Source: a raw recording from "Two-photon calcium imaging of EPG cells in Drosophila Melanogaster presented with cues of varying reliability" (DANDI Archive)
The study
The authors image EPG neurons, the head-direction (compass) cells of the Drosophila central complex, in flies given direction cues of varying reliability, and ask how reliability shapes the head-direction signal and how cues are combined and learned.

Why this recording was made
It is one of many. A head-fixed adult female (fly 55, 60D05/GCaMP7f) walks on an air-supported ball in closed loop, so the cue moves with her own turns. A bright stripe alone is the cue until 19.8 s (end of a 589 s block), then wind alone, before any conflict between cues. Her heading on the ball was recorded. The protocerebral bridge, a row of glomeruli in which each half maps the full circle of directions, runs across the frame. GCaMP7f brightens with calcium, a proxy for activity. Top: fluorescence. Bottom: same view, rise above each pixel's 20th percentile in the clip; leftover brain movement also shows there. Two-photon, mean of 12 planes, 3 volumes averaged per frame; 183 frames, 0 to 59.47 s. Rigid in-plane motion correction, smoothed, fixed contrast, rotated, possibly mirrored; scale not recorded. Nobody chose it for its content; it may be uneventful.

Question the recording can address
How does activity along the bridge relate to the fly's heading, before and after the cue switch?

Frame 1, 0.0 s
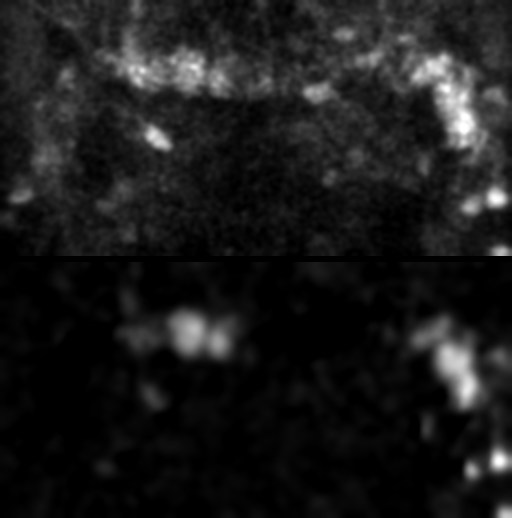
The EPG neurons are the fly's compass. Each has its dendrites in one wedge of the ellipsoid body and sends an axon to one glomerulus of the protocerebral bridge, so a single bump of activity on the ring appears as two bumps here, one per half of the bridge [PMC5440168]. Other work suggests that recurrent excitation and broad inhibition, partly from Delta7 neurons in the bridge, hold the bump together. Self-motion signals shift it as the fly turns, while inhibitory ring neurons carrying visual or wind direction anchor it through plastic synapses. The experiment will test whether the compass stays coherent and keeps its offset from heading when the stripe gives way to wind.

For now the stripe is the only cue, and the network holds one patch of raised calcium in each half: one spans a few neighbouring glomeruli fairly close to the midline, the other fills the outer, bending part of the opposite half. That arrangement fits two copies of one direction estimate, since the two maps run in parallel rather than as mirror images. The glomeruli between them stay near baseline, as expected under inhibition. Compact bright spots beyond the bridge's outer end are probably cell bodies or neurites of labelled neurons. Heading is recorded as degrees turned since this moment, so the bump's present place serves as the reference for any later change in offset.

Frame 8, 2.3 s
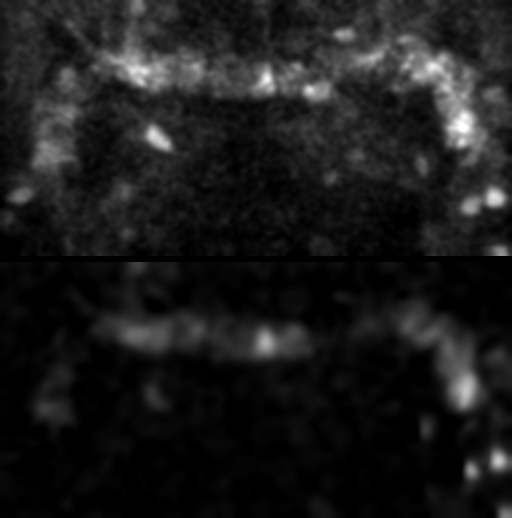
The compass held one direction estimate for more than a second, then began to rearrange between about 1.6 and 2.3 s although the fly hardly turned. In the first half, the patch in the straight part lost calcium, most strongly toward the midline, while the same half's outer arm rose weakly. In the other half, the bend dimmed, activity persisted best at its outer end, and a patch appeared just across the midline. Activity leaving one end of each half and reappearing at the other is what two parallel circular maps should do as one bump moves.

Her recorded heading changed by only about 10 degrees in the first 1.5 s and 3 degrees in the next, far less than a shift of this size should need. The bump is therefore probably leaving its old offset from heading rather than following a turn. The cause is not reported; uneven PEN drive or a weak hold by the stripe are guesses.

The shift is incomplete. Weak activity remains at both former sites, making the profile broad and low. GCaMP decay and volume averaging could smear a moving bump, but the network may also be briefly less focused. Bright spots outside the bridge barely move, arguing against brain motion. The stripe is still on, so cue loss is not the cause.

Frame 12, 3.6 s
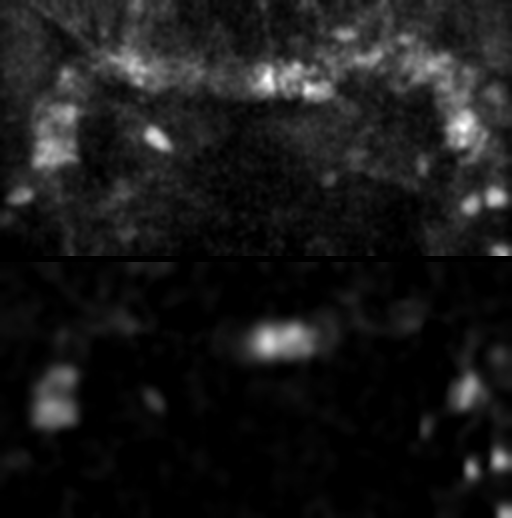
The compass has finished rearranging into one focused direction estimate, now lying across the seam where each half of the bridge starts and ends its map. The three patches fit this: EPG activity sits at both ends of each half, and the two inner ends meet at the midline. The bump has moved by a little over two glomeruli, about 100 degrees on the ring.

The trailing glomeruli in the straight part and the bend lost most of their calcium by about 2.6 s and faded further after that. The first half's outer arm then filled from its tip inward, with the end glomerulus rising first and its neighbour by 3.3 to 3.6 s. The midline patch strengthened on its far side, while the opposite outer end dimmed by about a third. All these changes run in the same direction around the map.

No turn of matching size accompanied them: her recorded heading moved only from 10 to 13 degrees between 1.5 and 3.0 s. The estimate has therefore changed its offset from heading by roughly a quarter turn, with the stripe on. Slow shifts between bump and heading are known from other flies [PMC5440168], though what caused this one is unknown. The refocusing suggests that the earlier broad profile was a bump in transit plus GCaMP decay; inhibition probably silenced the old site.

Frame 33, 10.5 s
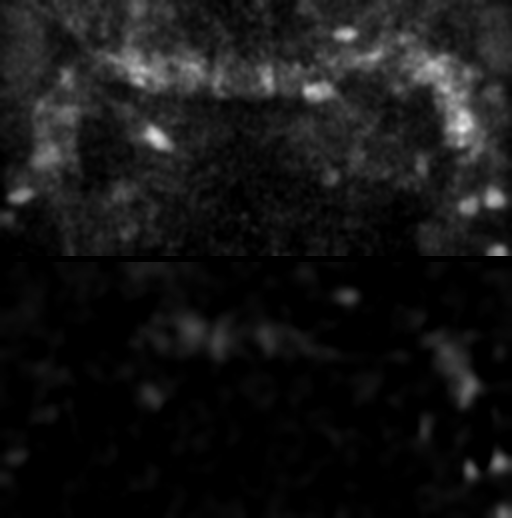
The compass estimate first held, then crept further round the map, weakened, and finally moved back toward its starting direction, all while the fly scarcely turned. EPG activity stayed across the seam until about 5.9 s. By 7.2 s the second half's outer end had lost most of its calcium, while activity spread outward from the midline in that half and strengthened higher in the first half's arm. Both copies therefore shifted the same way, as one bump should.

From 7.2 to 9.1 s the glomeruli dimmed almost in place. By 10.5 s the arm is nearly silent, and weak activity occupies the straight part beside the midline and the opposite bend and outer end, the matching pair seen at the start. This is a reversal of the bump without a turn back: her recorded heading stayed at 13 degrees until 7.5 s and then rose only to 19 degrees. The old offset is probably being regained, perhaps by stripe input.

The bump is now broad and faint. In other flies EPG bump intensity rises with turning speed and forward walking [PMC5440168], and two other flies in this dataset also dimmed while their heading was fixed, so stillness probably explains the weakness. Most spots outside the bridge persist, arguing against bleaching, though those beyond the second half's outer end dimmed, so slight movement may add to it. The stripe is still on.

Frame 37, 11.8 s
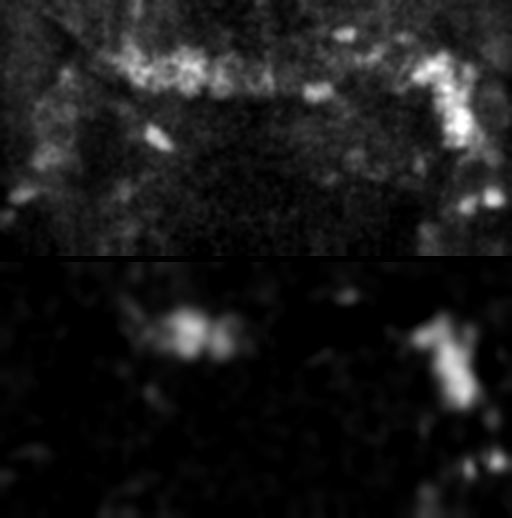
The compass has regained a strong, focused direction estimate near the one it held at the start. Until 10.8 s the EPG bump stayed faint and broad. Over the next second both copies gained calcium together: two neighbouring glomeruli in the straight part of one half, and the bend and outer arm of the other. The glomeruli at the midline flared weakly at 10.8 to 11.1 s, then fell as the straight-part pair rose. In the opposite half the outer end led and the bend filled toward the midline. Both copies thus shifted the same way, opposite to the first rotation, which strengthens the reversal reading.

The recovery came as the fly began to turn: her heading rose from 19 degrees at 10.5 s to 57 degrees at 12.0 s after seconds of near stillness. Recurrent excitation probably rebuilt the peak while inhibition silenced its flank, with movement raising the drive to the whole network. The bump moved about 50 degrees, somewhat more than the fly turned, so part of the shift probably restored the earlier offset. Spots beyond the second half's outer end brightened too, but those elsewhere did not, so refocusing alone is unlikely to explain a gain shared by both halves. Recovery with the stripe still on shows that the earlier weakness was transient.

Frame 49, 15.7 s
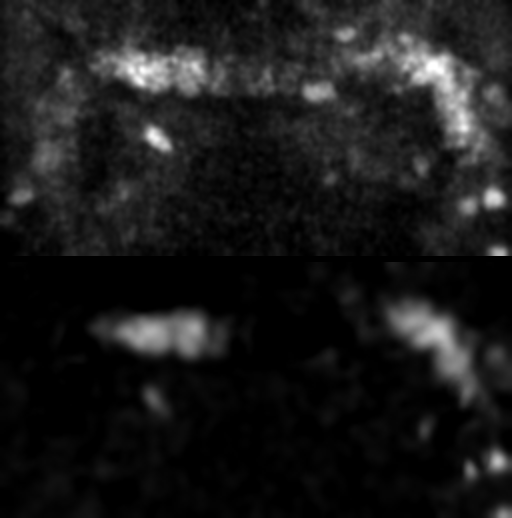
The compass first held its direction estimate, then turned it slowly, continuing the sense of the earlier reversal. Until about 13.1 s both EPG patches kept their places, and only their strengths varied slightly. From 13.7 s they moved together. In the first half, activity spread outward along the straight part, away from the midline, while the glomerulus on the midline side faded. In the other half, the outer arm lost calcium as the bend's midline side gained it, clearly so by 14.4 s. Shifts in the same sense along both parallel maps fit one rotating bump, displaced by roughly one glomerulus in about 2 s.

Here the shift accompanies a real turn. Her heading rose from 57 degrees at 12.0 s to 74 at 13.5 s and 113 at 15.0 s, and the bump followed by about 45 degrees, lagging behind and covering less angle than she did. PEN neurons excited by the turn probably nudged it between neighbouring glomeruli. The bump is now somewhat broader, perhaps because it straddles neighbouring glomeruli and GCaMP lags behind. Spots outside the bridge stayed in place, so brain movement does not explain the shift.

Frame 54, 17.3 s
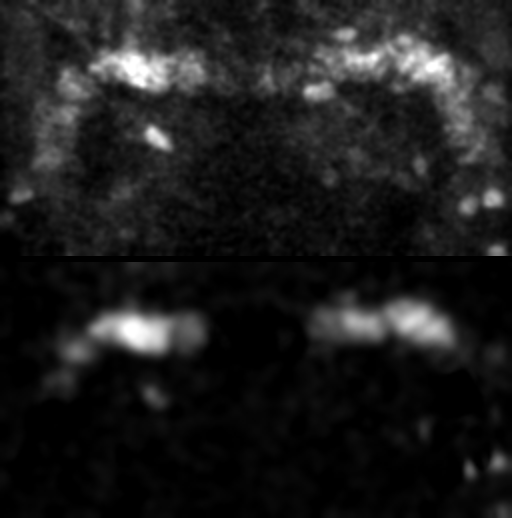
The compass held its direction estimate for about a second, then rotated further in the same sense, and faster than in the last shift. Until 16.7 s both EPG patches stayed in place. By 17.0 s the first half's activity had begun to spill around the bend while its midline-side glomerulus faded. In the second half, the outer arm lost its raised calcium as straight-part glomeruli nearer the midline lit up, and these strengthened by 17.3 s. The bump advanced by about one to two glomeruli in roughly 0.6 s, with leading EPG neurons recruited and trailing ones silenced, and the two copies shifted by about the same amount.

The fly was turning in the matching sense but slowly: her heading rose only from 124 degrees at 16.5 s to 140 at 18.0 s. The bump thus jumped about 60 degrees with a turn of some 10 degrees, after covering less angle than her turn in the preceding seconds. One reading is that the stripe, through ring neurons, pulled the compass back into register; a brief fast turn between heading samples is a less likely alternative, since she did not turn far overall. Each copy is broad, probably because the bump is in transit and calcium lags. The stripe is still on, so cue loss cannot be the trigger.

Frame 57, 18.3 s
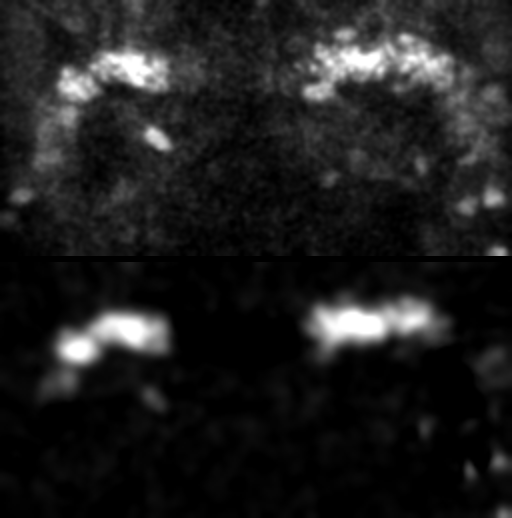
The compass kept rotating in the same sense, by up to about one glomerulus in a second, while its signal strengthened. In the first half, the trailing glomerulus nearest the midline faded steadily and was near baseline by 18.3 s, as the glomerulus at the bend rose until it rivalled the straight-part peak. In the second half, the straight part gained calcium and spread toward the midline, overtaking the bend, whose outer side dimmed. The two copies stay in step, as one estimate should.

The fly was still turning the same way, reaching 140 degrees at 18.0 s from 124 at 16.5 s, at only about 10 degrees per second. The bump moved about 35 to 40 degrees in a second, so it again outran her turn, with PEN input or stripe correction probably exciting the leading EPG neurons while inhibition and GCaMP decay cleared the trailing ones. Calcium rose in both halves but not in the spots outside the bridge, so drive to the network probably increased; turning was no faster than earlier, so something else, such as forward walking or agreement between stripe and self-motion, may have set it. The stripe is still on, so this bump is strong and coherent under visual control.

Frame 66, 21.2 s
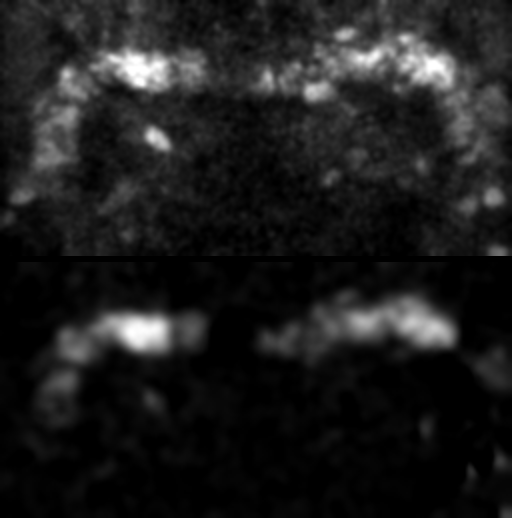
The compass held a strong, nearly still estimate until the cue switch at 19.8 s, then became broader and weaker and shifted its weight back against the recent rotation. By 20.3 s the first half's arm had brightened beyond the bend, with a faint matching rise toward the midline in the second half, so the bump initially crept onward. By 20.9 s the reversal had begun: in the first half the bend dimmed and the glomerulus on the midline side lit up, while in the second half the straight part lost calcium and the outer bend gained it.

The fly did not turn back: her recorded heading rose from 162 degrees at 19.5 s to 169 at 21.0 s. A bump moving back by about one glomerulus while she kept her course, or turned slightly the other way, means that the offset from heading changed within about a second of the switch. A quick turn and return between heading samples is possible but would not leave the bump displaced.

The leading flanks also stayed raised or rose, including near the midline, so slow GCaMP decay alone does not explain the breadth. Weaker inhibitory shaping while stripe input to ring neurons gives way to wind input could contribute. The timing suggests a response to the switch, but the offset had also shifted under the stripe, so coincidence remains possible.

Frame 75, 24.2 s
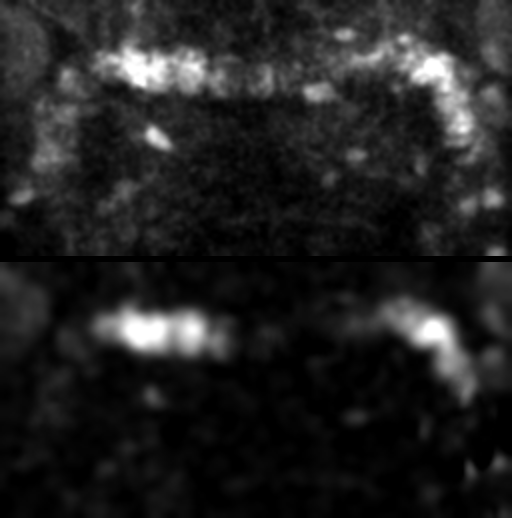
The compass held a broad, nearly still estimate for over 2 s after its first shift, then sharpened and rotated further against its pre-switch direction. Until 23.5 s weak activity persisted in the first half's arm and in the second half's straight part, with only small fluctuations. That is too long for leftover GCaMP signal or a brief overshoot, so the breadth was probably a sustained, less focused network state. During it the fly turned about 40 degrees onward, to 210 degrees at 22.5 s, without the bump following.

Between 23.5 and 24.2 s these leading flanks fell close to baseline. The first half's midline-side glomerulus strengthened, while the second half's outer bend and arm filled, so both copies shifted in the same sense by one to two glomeruli. This time the fly was turning back, to 140 degrees by 24.0 s, which is the sense that should move the bump this way. A fast turn could boost PEN drive and inhibition and so both shift and sharpen the bump; wind input regaining control is another possibility. Tissue appearing beside the bridge suggests some brain movement, but the paired shift favours a neural change. Wind alone can evidently accompany a focused bump, though turns in this interval were followed unevenly.

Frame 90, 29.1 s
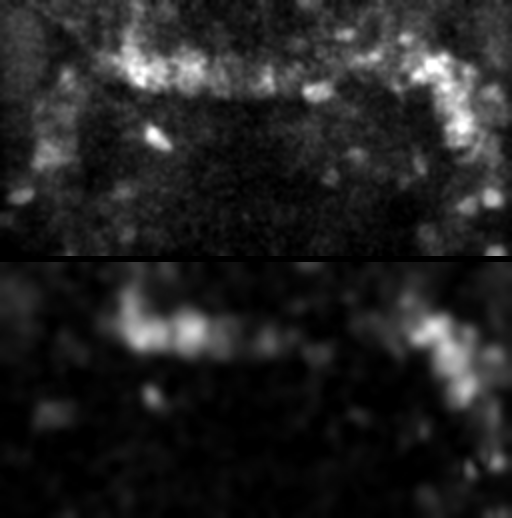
With wind as its only cue, the compass held nearly the same direction estimate for about 4 s, then weakened and edged further in the same sense as the last shift. Until 28.1 s both EPG peaks stayed in the first half's straight part and the second half's bend. Around 25.8 to 26.8 s, the first half's arm and the second half's straight part rose faintly together, and by 27.4 s this had largely reversed, a wobble that hardly displaced the peaks.

The steadiness did not come from a straight course. Her heading fell from 140 degrees at 24.0 s to 68 at 25.5 s and returned to 119 by 27.0 s. The wobble runs in the sense of the return turn, so it may be a response to it, but the peaks barely followed a swing of 50 to 70 degrees. Recurrent excitation and inhibition probably held the bump in place; whether wind helped is not shown.

By 29.1 s the peaks had dimmed. In the first half the outer glomerulus lost more calcium than its midline-side neighbour; in the second, the bend faded while the outer arm held up. By then she had stopped turning, staying within 2 degrees from 27.0 to 28.5 s, and low movement may explain the weakening. Spots beyond the second half's outer end dimmed while others did not, and tissue emerged above the first half, so some brain movement contributes.

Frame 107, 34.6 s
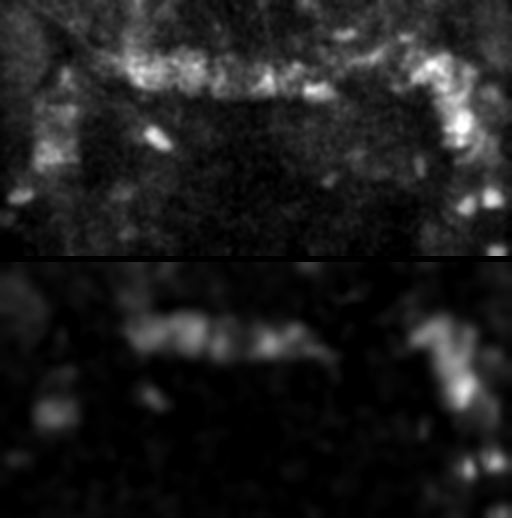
The compass now holds a weak, broad estimate that is leaning further in the same sense as the last shifts. EPG calcium fluctuated over these 5 s, dipping around 31.0 s and partly recovering by 32.0 s, but the outer straight part of the first half ends clearly weaker. From about 30 to 32 s, the tip of that half's arm stayed slightly raised, while the midline glomeruli rose, fell near 33.7 s and rose again. In the second half the bend dimmed and the outer arm became the peak. These regions lie on the same flank of the bump, next to the seam of the map, so this looks like one estimate spreading rather than two competing ones.

The fly scarcely turned: her heading went from 115 degrees at 30.0 s to 105 at 31.5 s and 108 at 34.5 s. The lean, about one glomerulus since 28.5 s, is several times larger than her net turn, so the estimate is drifting. Weak self-motion drive probably leaves the peak small and its flank poorly inhibited. A less certain wind anchor could do the same, but the bump was also faint and broad at 10.5 s with the stripe on, when she was likewise hardly turning, so wind need not be the cause. Bright spots beyond the second half's outer end strengthened, so slight brain movement may contribute to its outer peak.

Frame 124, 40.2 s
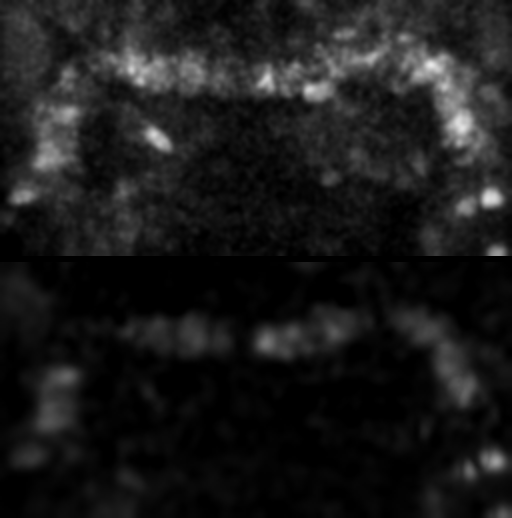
The compass held its direction estimate for about 3 s, then lost its peak and began moving across the seam of its map, in the same sense as the last shifts. Until 37.3 s EPG activity stayed in the first half's straight part and the second half's outer arm, while the midline flank weakened. By 38.2 s both patches were dimming. By 38.9 s the first half's arm had risen, and glomeruli beside the midline in the second half brightened; by 40.2 s this activity had spread outward through that half's straight part and higher in the arm.

The paired shift fits one moving bump, but it does not fit the fly's turn. She turned steadily from 108 degrees at 34.5 s to 145 at 37.5 s and 173 at 40.5 s. Turns in this sense moved the bump the opposite way under the stripe, yet here it first stayed put and then drifted against the expected direction. The offset from heading is therefore changing by more than 100 degrees, so wind is not holding the compass to one mapping here.

The old sites remain weakly active and almost every glomerulus now carries a little calcium, so the network may also be poorly focused, with weak turning drive or an uncertain wind anchor. Similar breadth at 2.3 s resolved within about a second. Opposite changes in spots near the two outer ends suggest slight brain movement, but this would not explain the spread from the midline.

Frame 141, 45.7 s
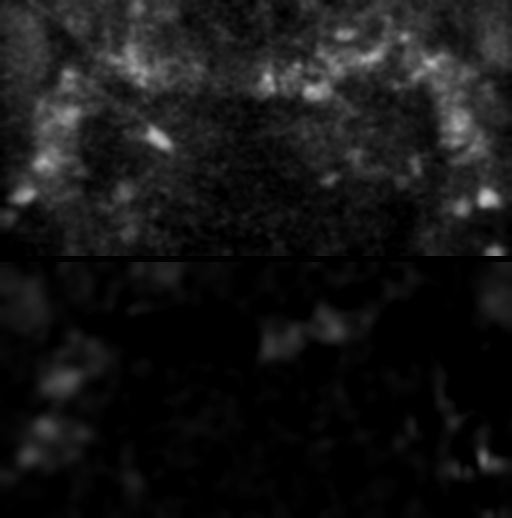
The compass resolved its broad profile into one estimate across the seam, then crept onward and weakened. By 41.2 s EPG calcium had fallen in the first half's straight part and the second half's bend, and by 42.2 s activity was concentrated in the first half's arm and beside the midline in the second half. The second half's outer end faded last, by about 43.8 s. As at 2.3 s, the breadth was therefore mostly a bump in transit, now with wind as the only cue.

From 43.1 to 45.7 s activity moved higher in the first half's arm and outward along the second half's straight part, a matched shift of well under one glomerulus. No turn drove this: her recorded heading stayed at 176 to 177 degrees from 42.0 to 45.0 s. The bump is probably drifting on its own, as a ring attractor may when turning input is absent and its anchor is weak, while inhibition clears the old sites.

Both copies then dimmed, as they did at 7.2 to 9.1 s near this position under the stripe. She was hardly turning on both occasions, so stillness is a better explanation than wind or the map's seam, although forward walking is not reported. Changes in outer spots and tissue above the bridge suggest that brain movement contributes, mainly at the second half's outer end.

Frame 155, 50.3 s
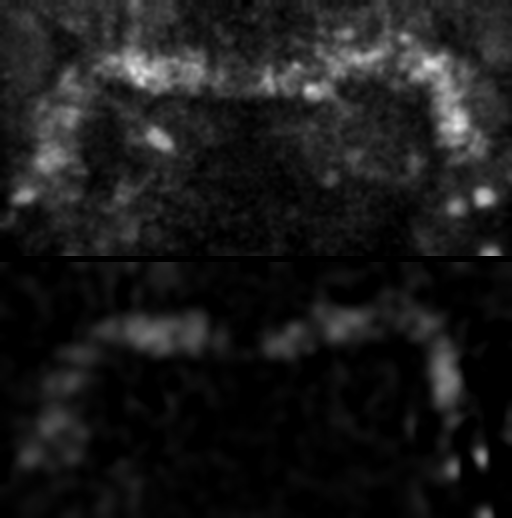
The compass stayed weak until about 47.4 s, then regained strength and swung back across the seam of its map, reversing the rotation of the previous notes. At 48.0 s EPG calcium rose together in the first half's arm, beside the midline and in the second half's outer arm. By 48.7 s the first half's activity was strongest toward the arm's tip, and it then reappeared from the midline side, filling the straight part by 50.3 s. The second half's outer arm meanwhile filled toward the bend as its midline glomeruli faded.

This order fits one rotating bump, and the fly was turning: after resting at 177 degrees until 46.5 s, her heading rose to 198 at 48.0 s and 212 at 49.5 s. She continued the way she had last turned rather than turning back, and the bump now moves in the sense expected of such a turn, probably through PEN input. The return of strength as she began to turn again matches the recovery at 11 s.

The bump is nearing its 37 s position again, but she then faced about 140 degrees and has now turned at least 70 degrees beyond that, so the same place in the map stands for different headings. Activity persists at the old sites and on the leading flank, so the bump is still broad, partly from GCaMP lag. The outer spots shifted, but brain movement cannot explain the paired handover.

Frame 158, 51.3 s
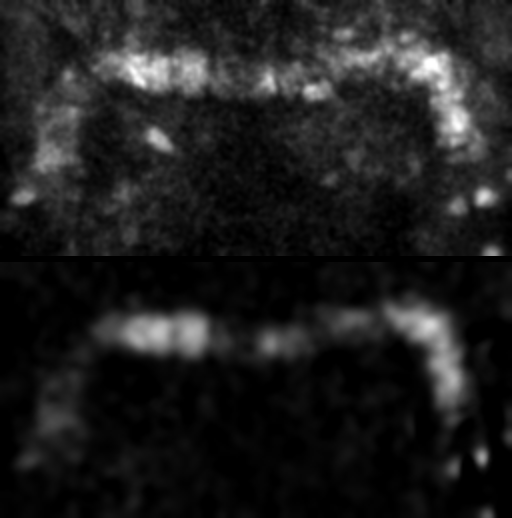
The compass is now concentrating its estimate into a strong peak at the site it reached in the swing back, and advancing slightly further in the same sense. In the first half, the neighbouring straight-part glomeruli gained EPG calcium without clearly moving, roughly doubling, while the arm rose briefly until 51.0 s and then fell back. In the second half, the outer arm had led; the bend filled by 50.6 s and was the brightest part by 51.3 s. The straight part and the midline glomeruli of that half stayed weakly active, so clearing of the old sites is incomplete.

The rise in gain coincides with one of the fastest turns so far: her heading went from 212 degrees at 49.5 s to 288 at 51.0 s, about 50 degrees per second. EPG bumps strengthen with turning speed in other flies [PMC5440168], so movement-related drive probably feeds recurrent excitation here. Outer spots hardly changed, so refocusing is unlikely.

This paired pattern closely resembles 11.8 s under the stripe, when a turn also ended a period of stillness. The network can form a similarly strong bump with wind alone, but not at the same offset: she was near 50 degrees then and is near 290 degrees now.

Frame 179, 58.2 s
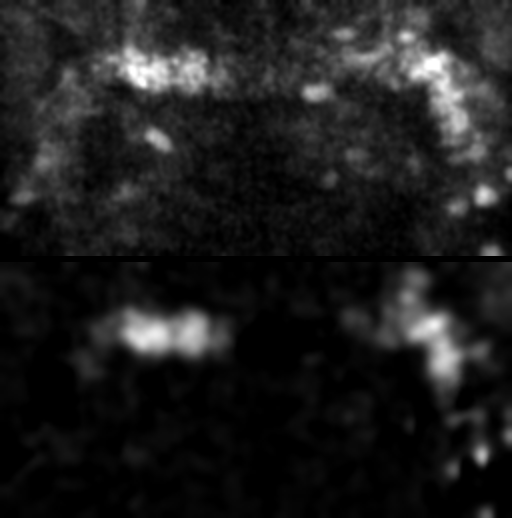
The compass held nearly the same direction estimate for about 7 s with wind as its only cue and became more focused, even though the fly kept turning. Both EPG peaks stayed in place, in the first half's paired straight-part glomeruli and in the second half's bend and outer arm. The opposing flank, comprising the midline glomeruli and the first half's arm, dimmed by 52.3 s, rose weakly together at 53.6 s while the peaks dipped, and was close to baseline from 55.9 s. That return shows the residue was not just slow GCaMP decay: those neurons were briefly active again before input fell or inhibition, perhaps via Delta7 neurons, silenced them.

Within the second half, the brightest point moved from the arm to the bend, at most a sub-glomerular drift. Tissue appearing above and beside the bend suggests brain movement, which could explain this, but not the loss of flank activity in both halves.

Wind alone can therefore accompany a sharp, stable bump, but stability is not accuracy. Her heading rose from 306 degrees at 52.5 s to 344 at 57.0 s and was near 380 by 58.2 s, a turn of over 70 degrees that should carry a tracking bump more than one and a half glomeruli along; it moved by less than one. The flank's rise at 53.6 s came when turning had paused. The network's own stability, or wind input that did not follow her turn, probably held the bump.

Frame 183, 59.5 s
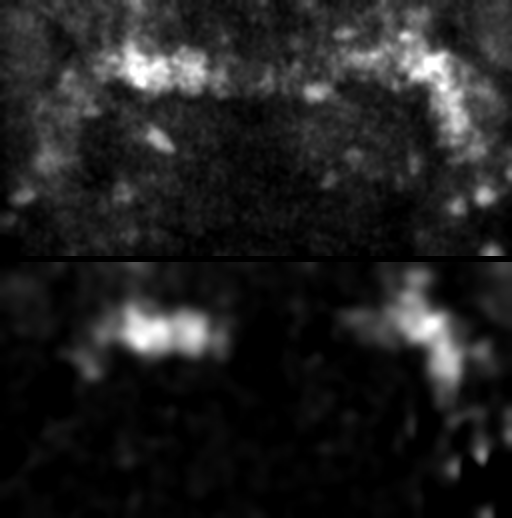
The compass ends the clip still holding one strong, focused direction estimate, with at most a slight lean in the same sense as the swing back near 50 s. By 58.8 s, EPG calcium in the first half had gained in the outer of the two straight-part glomeruli relative to its midline-side neighbour, and a faint rise appeared beyond it at the top of the arm. In the second half, the midline side of the bend brightened as the outer arm dipped, but the arm had partly recovered by 59.5 s. The matched sense in both halves suggests a small wobble of the bump. It is the sense expected of her latest turn, which reached 394 degrees at 58.5 s, the last recorded heading, but it is far smaller than the 50 degrees she turned in the preceding 1.5 s. Tissue showing above the bend means brain movement may contribute.

Nearly 40 s after the stripe went off, the network can therefore still form, move and hold a single bump. Those are properties of the ring's recurrent circuit. Wind has not kept it at one offset: the bump sits almost where it did at 24.2 s, although the fly has since turned through most of a circle.

